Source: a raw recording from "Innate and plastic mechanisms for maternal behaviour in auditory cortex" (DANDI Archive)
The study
The authors image calcium in excitatory or inhibitory neurons of the auditory cortex of female mice while playing tones, pup distress calls and altered calls. They ask how much of the cortex's sensitivity to pup calls is innate and how experience with pups and oxytocin shape it.

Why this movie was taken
It is one of many recordings from virgin females co-housed with a mother and litter, tested for pup retrieval every 12 h and imaged at several stages; this one is 24 h after first retrieval. Pup calls morphed in tempo (changed interval between syllables) were played; the session label includes 71b, listed as a prototypical call. Sound times are not stored. One grey panel shows in vivo two-photon imaging of a calcium indicator (type not recorded) in inhibitory neurons; cells brighten as calcium rises with firing. Genotype field: C57BL/6. The clip is 232 frames, about 0.26 s apart, 0 to 59.14 s, an excerpt (raw frames 428-661 of 2020). It is a 3-frame running mean (0.8 s), lightly smoothed, with fixed contrast, and not corrected for motion or bleaching. Scale not recorded; the picture may be rotated or mirrored. The excerpt was not chosen for its content and may be uneventful.

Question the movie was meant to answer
Do inhibitory neurons change in brightness while tempo-morphed pup calls are played, and if so, which cells and when?

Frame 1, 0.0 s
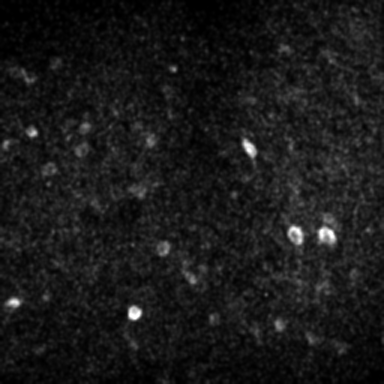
These are inhibitory (GABAergic) interneurons in the auditory cortex of an awake-state-unspecified virgin female, 24 h after she first retrieved a pup. In cortex generally, such cells are a sparse minority that receive thalamic and local excitatory input and release GABA onto pyramidal cells and each other, sharpening tuning and timing. When they spike, calcium enters through voltage-gated channels and the indicator brightens, then dims over roughly a second or longer as calcium is cleared. Calls with altered syllable intervals test whether this inhibition follows pup-call tempo, which other work suggests is plastic with maternal experience.

About twenty scattered somata stand out from dim neuropil, fitting a sparse population. Two bright neighbours and several dimmer cells show a ring of cytoplasm around a darker nucleus, as expected when the indicator is excluded from it. A spindle-shaped cell gives off a thin process, probably a dendrite; its shape hints at a bipolar interneuron but cannot identify the subtype. One compact round cell is filled throughout, perhaps from high expression, nuclear entry of indicator or an optical section missing the nucleus.

Brightness in one frame mixes calcium with indicator level and focal depth, so the bright cells may be firing or simply well labelled; only changes from here will tell.

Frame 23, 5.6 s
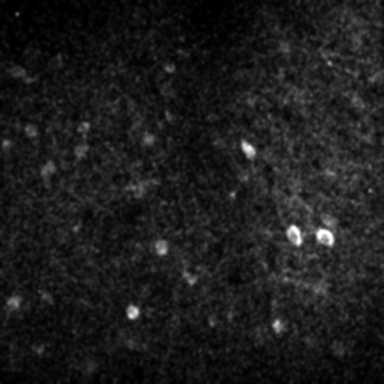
A few interneurons fire at different moments while most of the population holds steady. At the start, two cells on the left are probably finishing a burst, as calcium is cleared: the one near the lower edge loses about a quarter of its signal within a second and settles by about 3 s, while one higher up halves over roughly 3 s. By 1.0 s another cell in the upper left group brightens more than twofold, then loses most of that by about 2.8 s, the fast-rise, slower-fall shape expected of a spike burst.

The round cell and the small cell below the bright pair brighten together twice, near 1.0–1.3 s and again at 3.6–4.4 s. The round cell falls by almost half in between, while the small cell sags only slightly and is strongest on the second bout, near 4.1 s. That pairing could reflect a shared input, sound-driven or spontaneous, since sound times are missing.

The bright pair and the spindle-shaped cell change little, so their brightness probably reflects resting indicator level or sustained firing. After 5 s the neuropil brightens by about a fifth as the tissue shifts slightly, so a focus change may contribute to the late dimming of the round and small cells.

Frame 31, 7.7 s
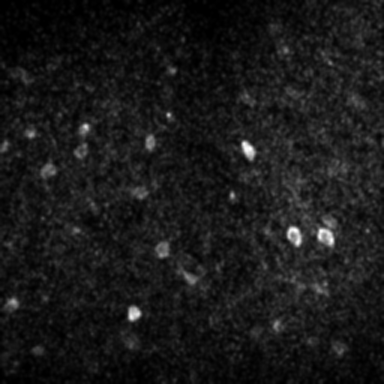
Most of the change here probably comes from the brain moving through the focal plane, not from coordinated firing. Around 6.1–6.7 s, two upper-left interneurons weaken while an upper-central one brightens, and a thin curved neurite and the spindle cell's process come into view. By 7.4–7.7 s the neurites have faded, the neuropil is darker, and many somata show crisp edges or nuclear-excluded rings. Calcium transients would not reveal new structures and sharpen many cells at once. Such displacement often accompanies animal movement, though behaviour is not recorded here.

The round cell has already regained most of its brightness by 6.4 s, before the view sharpens, so renewed spiking explains its recovery at least as well as refocusing. One upper-left cell more than doubles between 6.7 and 7.7 s, more than its neighbour just below, so it may have fired as well as returned to focus. The small cell below the bright pair keeps fading while others recover, consistent with calcium clearance, but a depth shift could also do this. The bright pair stays nearly steady, with no clear population response to sound.

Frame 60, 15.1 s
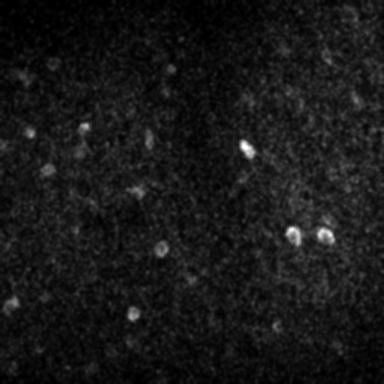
Three interneurons far apart, the round cell, the small cell below the bright pair and the upper-left cell suspected of firing earlier, dim together, and two of them later recover. The round and upper-left cells fall by 10.2 s, stay low to about 12.8 s, then rise from 13.8 to 15.1 s; the small cell falls by 10.0 s and stays low. The ring-shaped cell above the round one holds nearly steady, so calcium clearance followed by renewed spiking fits, perhaps from shared input. Another upper-left soma, however, brightens by about half as these cells dim and fades as they recover. A slow depth change would do that to cells lying at different depths, so focus remains a real rival.

On the right side, several cells brighten briefly in turn. The small cell below the pair peaks at 8.4 s, then a separate cell nearer the lower edge and one near the upper right both peak at 9.0 s; the former fades by 10.2 s and is lost by 11.3 s. That could be a small shared response to sound or arousal, but a profile beside the bright pair gains too, shortly after the displacement, so tilt is possible.

The bright pair stays high, its rings becoming less complete by 15.1 s, suggesting another slight depth shift.

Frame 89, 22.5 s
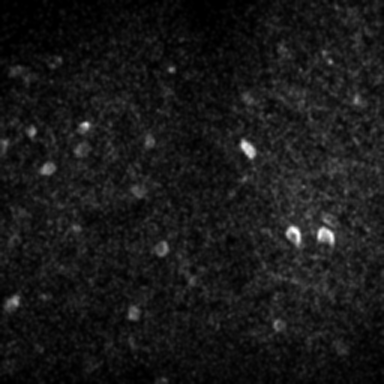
The small interneuron below the bright pair is probably firing in brief separate bouts: it is faint to 17.4 s, peaks near 18.4 s, is nearly gone at 20.0 s, peaks again at 21.2 s and is a dim ring by 22.5 s. Each bout fits a short spike burst followed by calcium clearance within about a second and a half. It is not the cell that flashed at 9.0 s, which lies closer to the lower edge and stays dim here.

The round cell also peaks at 18.7 s and falls to 20.5 s, but it joins the second bout only weakly and about half a second late, so any shared input drives the two cells unequally. Tissue movement still contributes: thin neurites below the bright pair and the spindle cell's process become clearer at 21.2 s, which could exaggerate that second flash. One upper-left cell brightens on its own at 15.4–15.9 s and fades by 17.4 s, possibly another short burst. The bright pair stays high, and most other cells change little. Tempo-linked firing is possible, but without sound times these bouts cannot be tied to calls.

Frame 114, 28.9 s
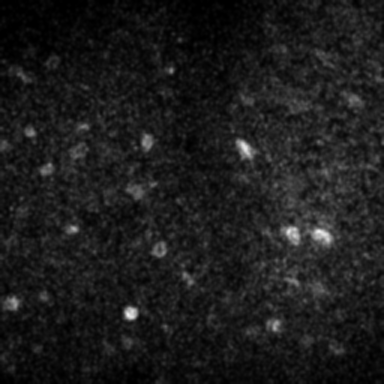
Two interneurons near the lower edge, the round cell and the small lower-right cell, are probably firing in overlapping bouts. Both brighten by 23.6 s; the small cell peaks at 25.6 s and is already falling at 26.9 s, when the round cell peaks, and both are dim at 27.9 s. The ring-shaped cell above the round one stays nearly steady and the bright pair keeps its rings through this rise and fall, so calcium entry during spiking and then clearance fits better than a focus change. The staggered peaks suggest partly shared drive, from sound, arousal or local circuits, with each cell responding on its own schedule.

The 28.9 s changes are less trustworthy. The tissue shifts sideways, the bright pair loses its clear rings, the spindle cell blurs and a neurite appears below the pair. An upper-central cell and a small left-hand cell brighten then, probably partly by entering focus. The round cell's rebound is strong enough to suggest renewed firing, but displacement may contribute.

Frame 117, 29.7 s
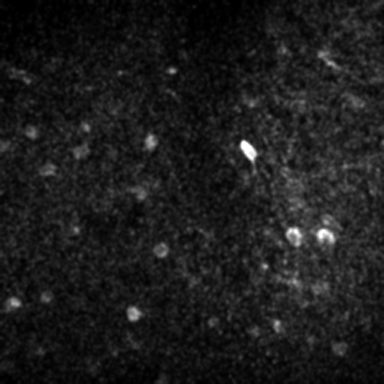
Brain displacement dominates this interval, although the spindle-shaped interneuron may also be firing. Its soma brightens steadily from 28.9 to 29.7 s and its thin process reappears. Meanwhile, the whole population shifts sideways together, the bright pair regains its nuclear-excluded rings, and a neurite near the upper right and a small spot below the pair come into view. Structures sharpening across the field point to a changed depth, with the tissue probably settling into a new plane. The spindle cell gains far more than the pair does, so calcium entry from a spike burst is plausible, but a thin cell body moving into the centre of the focal plane could produce the same rise. A slow decay with its outline still sharp would favour firing.

The small left-hand cell that brightened at 28.9 s has already faded to a faint spot, supporting a passing focus effect. The round cell also dims, through calcium clearance or depth change. Nothing here shows a coordinated call response.

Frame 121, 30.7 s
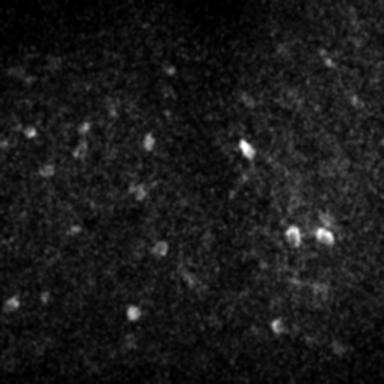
The tissue is still drifting in depth, so the spindle-shaped interneuron's earlier rise now looks more like passage through focus than a spike burst. Its soma stays saturated to about 30.2 s, then dims and shrinks from the process end while the process itself fades. Calcium clearance should dim the soma but leave its outline sharp, although some clearance could be hidden here. Other structures are resectioned meanwhile: the bright pair's rings turn into filled caps, the upper-right neurite breaks into spots, the small spot below the pair is nearly lost, and a faint oblique neurite appears beneath the spindle cell. I suggested the tissue was settling into a new plane, but it evidently had not.

The small lower-right interneuron grows rounder and brighter by 30.5–30.7 s, the round cell recovers slightly and one upper-left cell brightens. Renewed firing is possible in each, but their timing matches the drift, so none is convincing evidence of a call response.

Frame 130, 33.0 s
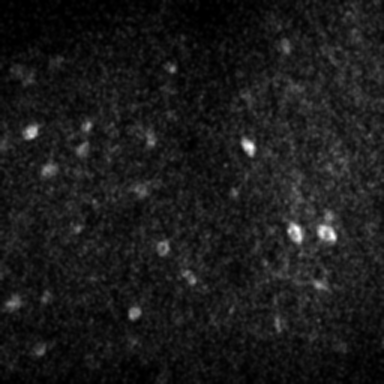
One upper-left interneuron is probably firing. Its soma doubles in brightness between 31.2 and 31.7 s, while the bright pair keeps clear nuclear-excluded rings, so calcium entry during a spike burst is plausible. The tissue is already shifting slightly at 31.2–31.5 s, however, and a ring-shaped neighbour in the same group brightens by more than half and sharpens with it, so part of the rise may be a new plane. Around 32.0–32.8 s the tissue jumps sideways: the soma looks double and the pair smears, which is one cell averaged across two positions rather than a second neuron. It is single again and still bright at 33.0 s, consistent with continued firing or slow calcium clearance.

The small lower-right cell goes the other way, fading from about 31.0 to 31.7 s, before the jump. This gives some support to a spike burst at 30.7 s, which I had attributed equally to drift. By 33.0 s it is only a thin streak, probably resectioned.

The spindle cell stays bright without its process, leaving its activity unresolved. These opposite changes argue against a uniform population response.

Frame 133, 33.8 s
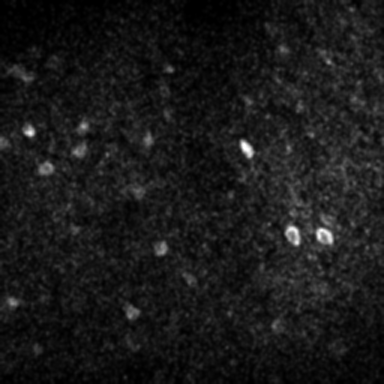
The interneurons are being sectioned at a new depth as the brain moves, and no new firing stands out. Nuclear profiles change in opposite directions: the bright pair regains crisp cytoplasmic rings by 33.8 s after the right-hand cell briefly looked filled at 33.3 s. The ring-shaped cell above the round one fills in, as if the plane now cuts its cytoplasm above or below the nucleus. The neurite below the pair disappears by 33.8 s, and the round cell becomes dimmer and irregular, so its fading cannot be read as calcium clearance alone.

The upper-left cell that probably fired at 31.7 s stays bright but occupies a smaller area, fitting gradual clearance or a shallower cut through the soma. The spindle cell remains bright and becomes narrower and sharper, probably because it is better focused. The small lower-right streak becomes a faint rounded profile, supporting resectioning of a cell that is still dim. No shared rise suggests a call response.

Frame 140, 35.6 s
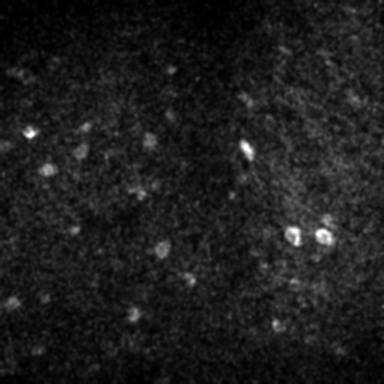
The brain makes a shallow excursion through the focal plane and partly returns, and two interneurons may fire during it. The bright pair's nuclear-excluded rings close into filled caps by 34.3–34.8 s, then reopen by 35.6 s, so the plane moves off their nuclei and back. The upper-left cell that probably fired at 31.7 s dims by 34.8 s and is bright again at 35.6 s. That timing follows the pair, so its dip cannot be read as calcium clearance nor its rebound as a new burst.

The small lower-right cell and the bright upper-left cell's smaller neighbour both rise from 33.8 s and peak near 34.3–34.6 s. The neighbour falls back below its starting level by 35.6 s, a burst-like course that also matches the excursion. The lower-right cell is the better candidate for firing: it more than doubles and remains brighter at 35.6 s than at 33.8 s, although the pair's rings are back. It now shows a crescent of cytoplasm, however, so better sectioning could contribute.

The right-hand neuropil brightens diffusely by 35.1–35.6 s, either from local activity in neurites or a denser layer entering focus. The spindle cell stays bright, and no shared response stands out.

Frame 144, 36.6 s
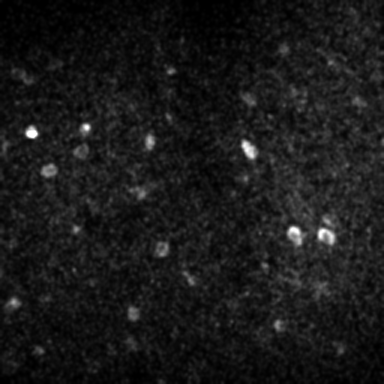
Two upper-left interneurons may be firing in succession, although the focal plane is still moving. The one that probably fired at 31.7 s brightens by 36.1 s into a compact, filled soma and stays there. Its smaller neighbour starts rising around 36.1 s and is clearly brighter by 36.6 s, its second rise in about two seconds. The two cells just below them do not brighten, and the bright pair gains little, so calcium entry during spiking is plausible; the first cell's rebound no longer simply follows the pair.

Resectioning remains a strong alternative. Two dim upper-left cells and the ring-shaped cell above the round one now show clearer nuclear-excluded rings, a nearby cell narrows, and the pair's outlines become arch-like. The right-hand neuropil also dims, through waning activity or a denser layer leaving focus. The round cell and the small lower-right cell fade slightly, so the latter's suspected firing was not sustained. There is no population-wide call response.

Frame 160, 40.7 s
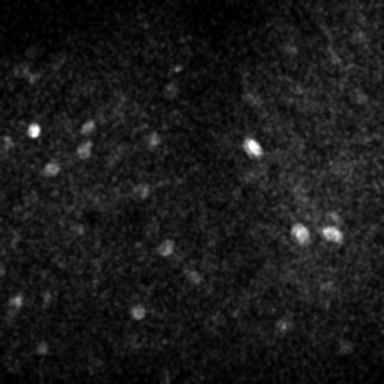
The focal plane is moving back and forth through these interneurons, and only one cell looks persistently active. The bright pair marks the motion: its nuclear-excluded rings blur at 37.4 s, reopen by 37.9–38.7 s, close at 39.4 s, reopen at 39.9 s and fill again at 40.7 s as the field shifts sideways. Repeated body movement is a probable cause, but behaviour is not recorded.

The upper-left cell that probably fired at 31.7 s stays bright throughout, at about three times its level before 29 s, through open and closed rings alike. Its nearest neighbours are raised far less, so prolonged spiking fits better than a high resting indicator level, although a plane that cuts this soma more fully could add to it and display saturation hides its fine variation. Its smaller neighbour fades by 37.9 s, then brightens again to a stronger peak near 39.0 s and fades once more by 40.7 s. Separate bursts could do this, but the neighbour is also resectioned.

The cell just below it fills by 40.7 s and the spindle cell broadens, both probably from the depth shift. The small lower-right cell stays dim. No shared call response appears.

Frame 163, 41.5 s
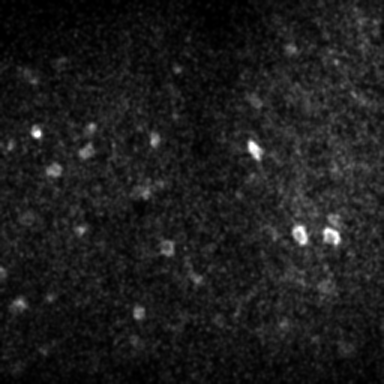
The interneurons return toward the plane that cuts through their nuclei, so most changes here are resectioning rather than firing. The bright pair's nuclear-excluded rings reopen by 41.0 s and stay crisp to 41.5 s, and the ring-shaped cell above the round one also regains its dark centre. The spindle cell narrows and its process reappears at 41.0–41.2 s in step with the rings, before partly fading. That coupling supports focus, not a spike burst, as the main cause of its earlier swings.

The upper-left cell that stayed bright through 40.7 s now contracts progressively to a small bright core. With the pair in good focus, this could be calcium clearance after prolonged firing, but a shallower cut through its soma would look the same.

A small left-hand cell between that group and the lower edge brightens by 41.5 s, perhaps firing, while the small lower-right cell stays faint. These differences again argue against a shared call response.

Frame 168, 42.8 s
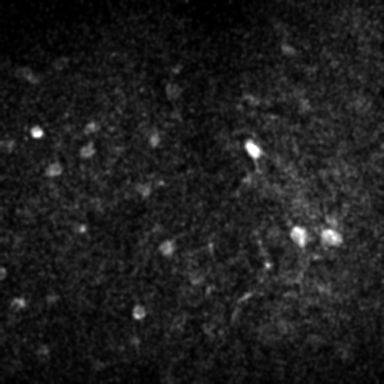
The brain again slides to the depth that cuts past the bright pair's nuclei, and this explains most of the change. From 42.0 to 42.8 s the pair's nuclear-excluded rings fill and the ring-shaped cell above the round one also fills, while the round cell gains a dark centre, as expected for somata lying at different depths. A spot and neurites emerge below the pair from 42.2 s. Similar processes appeared in earlier excursions, so the tissue is probably returning to a plane it has visited before.

The upper-left cell widens from its small core back to a full soma as the pair's rings close, so its earlier contraction was more likely a shallower cut than calcium clearance. The spindle cell's process now strengthens as the rings close, so I was wrong to treat open rings as its cue, though focus still fits.

The small left-hand cell is brightest near 42.0 s and then fades, which could be a short spike burst, but its decay overlaps the shift. No shared call response is evident.

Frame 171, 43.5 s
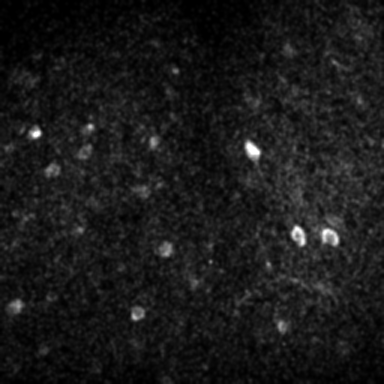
The brain slides back to the depth that cuts through the bright pair's nuclei, so resectioning again explains most of the change. The pair's nuclear-excluded rings begin to reopen at 43.0 s and are crisp by 43.3–43.5 s. Meanwhile the spindle cell's process weakens, the spot and oblique neurite below the pair fade, and a different curved neurite emerges beneath it. The upper-left cell contracts toward a bright core as the rings open, repeating its behaviour at 41.5 s; this strengthens the case for a shallower cut over calcium clearance.

The small lower-right interneuron is the main candidate for firing: indistinct at 42.8 s, it rises to a clear soma by 43.5 s, at least doubling. It was faint at 41.5 s when the pair's rings were equally open, so focus alone may not account for it, but lateral tilt or a slightly different plane could. The small left-hand cell keeps fading, and the right-hand neuropil dims. No shared call response is visible.

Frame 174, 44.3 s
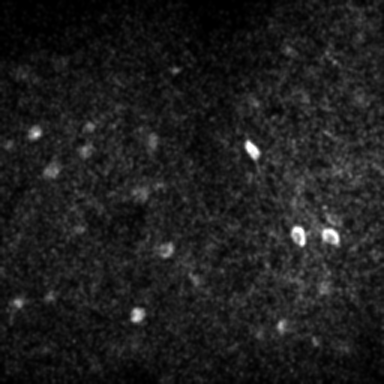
The interneurons are still being resectioned as the brain moves, now even though the bright pair barely changes. The pair keeps its nuclear-excluded rings, softening only slightly, yet the ring-shaped cell regains its dark centre while the round cell below it loses its own and brightens. The curved neurite and spot beneath the pair fade by 44.0 s as the spindle cell narrows and its process extends, and the lower-left soma shrinks to a small profile. A tilt, or a depth change that still cuts the pair's nuclei, could explain this, so I leaned too heavily on the pair as a focus gauge for the whole field.

The upper-left cell dims and loses its compact core, which could be calcium clearance, but its neighbours weaken and blur too. The round cell's rise could include firing, though its filled centre points to resectioning. The small lower-right cell stays visible but narrows, so its suspected burst remains unproven. No shared call response appears.

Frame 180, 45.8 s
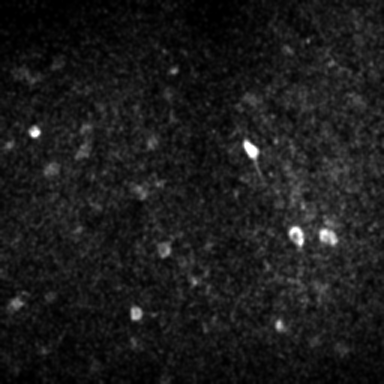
The round cell near the lower edge may fire a short burst here, although a brief focal excursion overlaps it. It brightens to about 45.1 s, then dims by 45.8 s, a time course that fits calcium entry and clearance. However, a dark centre appears as it dims, so part of the fall is a cut through its nucleus. The spindle cell's process also disappears from 44.5 to 45.1 s and returns by 45.3–45.8 s, while a faint link between the bright pair shows briefly around 44.8–45.1 s. That link is probably a neurite crossing the plane and is not evidence of a connection.

The small lower-right cell brightens by 44.8–45.1 s with the round cell and stays fairly bright, recalling their overlapping bouts near 25 s. Partly shared input is possible, as is local depth change. The upper-left cell recovers to a compact bright core by 44.5 s and holds it, so its earlier dimming was probably not sustained calcium clearance. Most other cells stay dim, with no population-wide call response.

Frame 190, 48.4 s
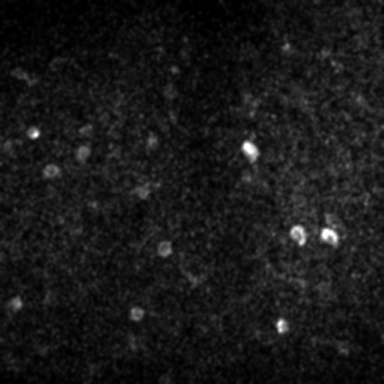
The small lower-right interneuron is probably still firing while the round cell goes quiet, although the plane has moved again. After a slight dip at 46.3 s, the small cell brightens by 47.1 s and stays bright to 48.4 s, longer than its earlier brief bouts and consistent with repeated spiking. The round cell instead dims by 46.3 s and stays dim as a ring. Its cytoplasmic rim has weakened too, so calcium clearance fits better than a nuclear cut alone. Their divergence weakens my suggestion of shared input near 45 s.

The bright upper-left cell declines steadily, losing about a third of its signal from 45.8 to 48.4 s, while the two somata nearest below it hold or gain slightly. Waning firing with calcium clearance fits that gradual course, although its profile is lopsided by 48.4 s, so a shifted section may contribute.

Depth change remains a rival explanation for all three: the spindle cell loses its process between 46.3 and 47.1 s and its soma broadens, two upper-left cells become rounder, and a dim profile next to the right-hand cell of the bright pair becomes clearer. No shared call response appears.

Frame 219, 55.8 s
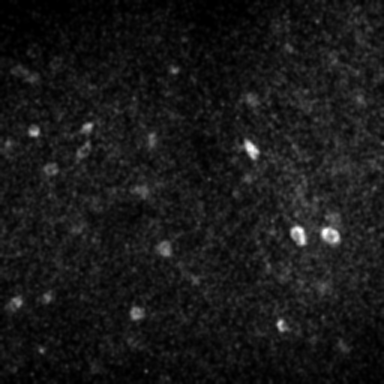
The small lower-right interneuron stays highly active to about 52 s, and the round cell joins it only briefly. The small cell holds a high plateau from 48.4 s with only a slight dip at 50.9 s, peaks at 51.7 s, falls by nearly half to 53.3 s, then peaks again at 55.0 s. A plateau of several seconds fits prolonged or closely repeated spiking, and its later falls fit calcium clearance. The round cell stays low until 51.2 s, nearly doubles by 52.0 s, is dimmer than before by 53.5–54.0 s and regains only a weak signal by 55.8 s, so any shared drive is incomplete.

The 52 s peak overlaps a focal shift: the right-hand cell of the bright pair fills and blurs, then regains its nuclear-excluded ring. The left-hand cell keeps its ring, which suggests a local tilt. The spindle cell broadens and dims at 53.3 s, then sharpens again, so its change is probably resectioning.

The bright upper-left cell falls further by 49.2 s, is lowest near 54.0 s and partly recovers at 54.8–55.3 s, as two small left-hand cells also brighten. Shared input could do this, but the right-hand pair cell fills again by 55.6 s, implicating depth too. No population-wide call response appears.

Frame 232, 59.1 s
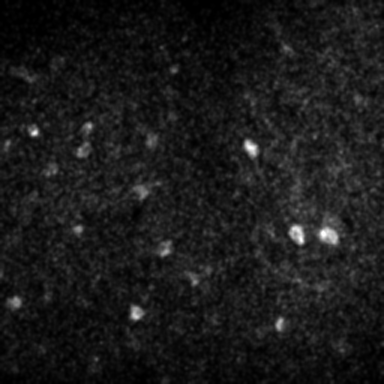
Three widely separated interneurons, the round cell, the small lower-right cell and the bright upper-left cell, dim together and then recover, through shared activity, brain movement or both. All three weaken by 56.8 s, stay low at 57.3 s and are bright again by 58.1–58.6 s. Calcium clearance followed by renewed spiking fits this pace. The small cell peaks at 58.4 s and the round cell at 58.6 s, and both have lost about a fifth of their signal by 59.1 s while the upper-left cell holds, so here the two lower cells rise and fall almost together. However, the ring-shaped cell opens around its nucleus during the dip, the right-hand cell of the bright pair becomes an arch, and the spindle cell's process returns near 58.6 s, so the plane moved too.

The small left-hand cell emerges by 58.1 s, through firing or resectioning.

Over the clip, the round and small lower-right cells are the best candidates for repeated bouts, and the bright upper-left cell for prolonged firing. I saw no population-wide response, and without sound times no bout can be tied to call tempo.

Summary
In auditory cortex generally, sparse GABAergic interneurons shape the tuning and timing of sound responses. Their spiking admits calcium, which brightens the indicator until clearance dims it. Here, activity looked sparse and cell-specific. Two left-hand cells faded over the first 3 s, and another brightened by 1.0 s and decayed by 2.8 s. The round cell and the small cell below the bright pair brightened together near 1 and 4 s, and both were low by 10–13 s. The small cell flashed again at 18.4 and 21.2 s, with the round cell strong at 18.7 s but weak and late at 21.8 s; they peaked at 25.6 and 26.9 s. Both rose again near 45, 52 and 58.5 s, but the small cell stayed high from 47 to 52 s while the round cell was mostly quiet. The longest change was in one upper-left cell: it rose at 31.7 s, stayed about three times its earlier level from 36 to 46 s, and declined by 49 s. The bright pair stayed bright throughout, from high indicator level or sustained firing.

Brain movement, clearest at 6.1–7.7 s and 28.9–44.3 s, repeatedly resectioned somata: nuclear-excluded rings opened and closed and neurites came and went. Many apparent brightness changes therefore do not report calcium.

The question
Partly. A few interneurons probably change calcium during the clip. The best candidates are the small cell below the bright pair (peaks at 4.1, 18.4, 21.2 and 25.6 s, and 47–52 s), the round cell (peaks at 1.3, 4, 18.7, 26.9, 45.1 and 52.0 s) and the bright upper-left cell (31.7 s, then about 36–47 s). Most other cells changed little or changed with focus, and I saw no population-wide response.

The movie cannot say whether tempo-morphed calls caused any of this. Sound times are missing, the 0.8 s averaging blurs syllable timing, and motion overlaps several bouts, including 45 and 52 s. In another recording of these cells, during pitch-shifted calls, the small and upper-left cells also brightened repeatedly, so such bouts are not special to tempo-morphed calls. The lack of a shared rise does not rule out small or cell-specific call responses.

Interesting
1. The round cell and the small cell below the bright pair brighten in overlapping but unequal bouts. After slow trends are removed their signals correlate at 0.44, above every time-shifted comparison, with the small cell leading by about 0.3 s. The correlation falls to 0.17, within chance, once variation shared with the rest of the field is removed, and it is also within chance in the pitch-shift recording. Shared drive is possible, but confidence is low, because shared movement could do the same. Test with motion-corrected, neuropil-subtracted traces, a calcium-independent second fluorophore, and lagged correlations with and without sound.

2. The upper-left cell's rise lasts over ten seconds, while its nearest neighbours gain far less. Prolonged firing is my preferred reading, with moderate to low confidence, because its profile also broadens and the whole view changed plane at about that time. A second fluorophore or a volumetric reference would decide.

3. The small left-hand cell between the upper-left group and the lower edge is not evident at 0.0 s, appears near 4–5, 7 and 29 s, peaks at 42.0 s, is nearly gone by 49 s and returns at 58 s. This coming and going argues against slow one-way drift, and leaves brief firing or brief passages through focus. Confidence is low. Volumetric imaging with a reference stack would decide.

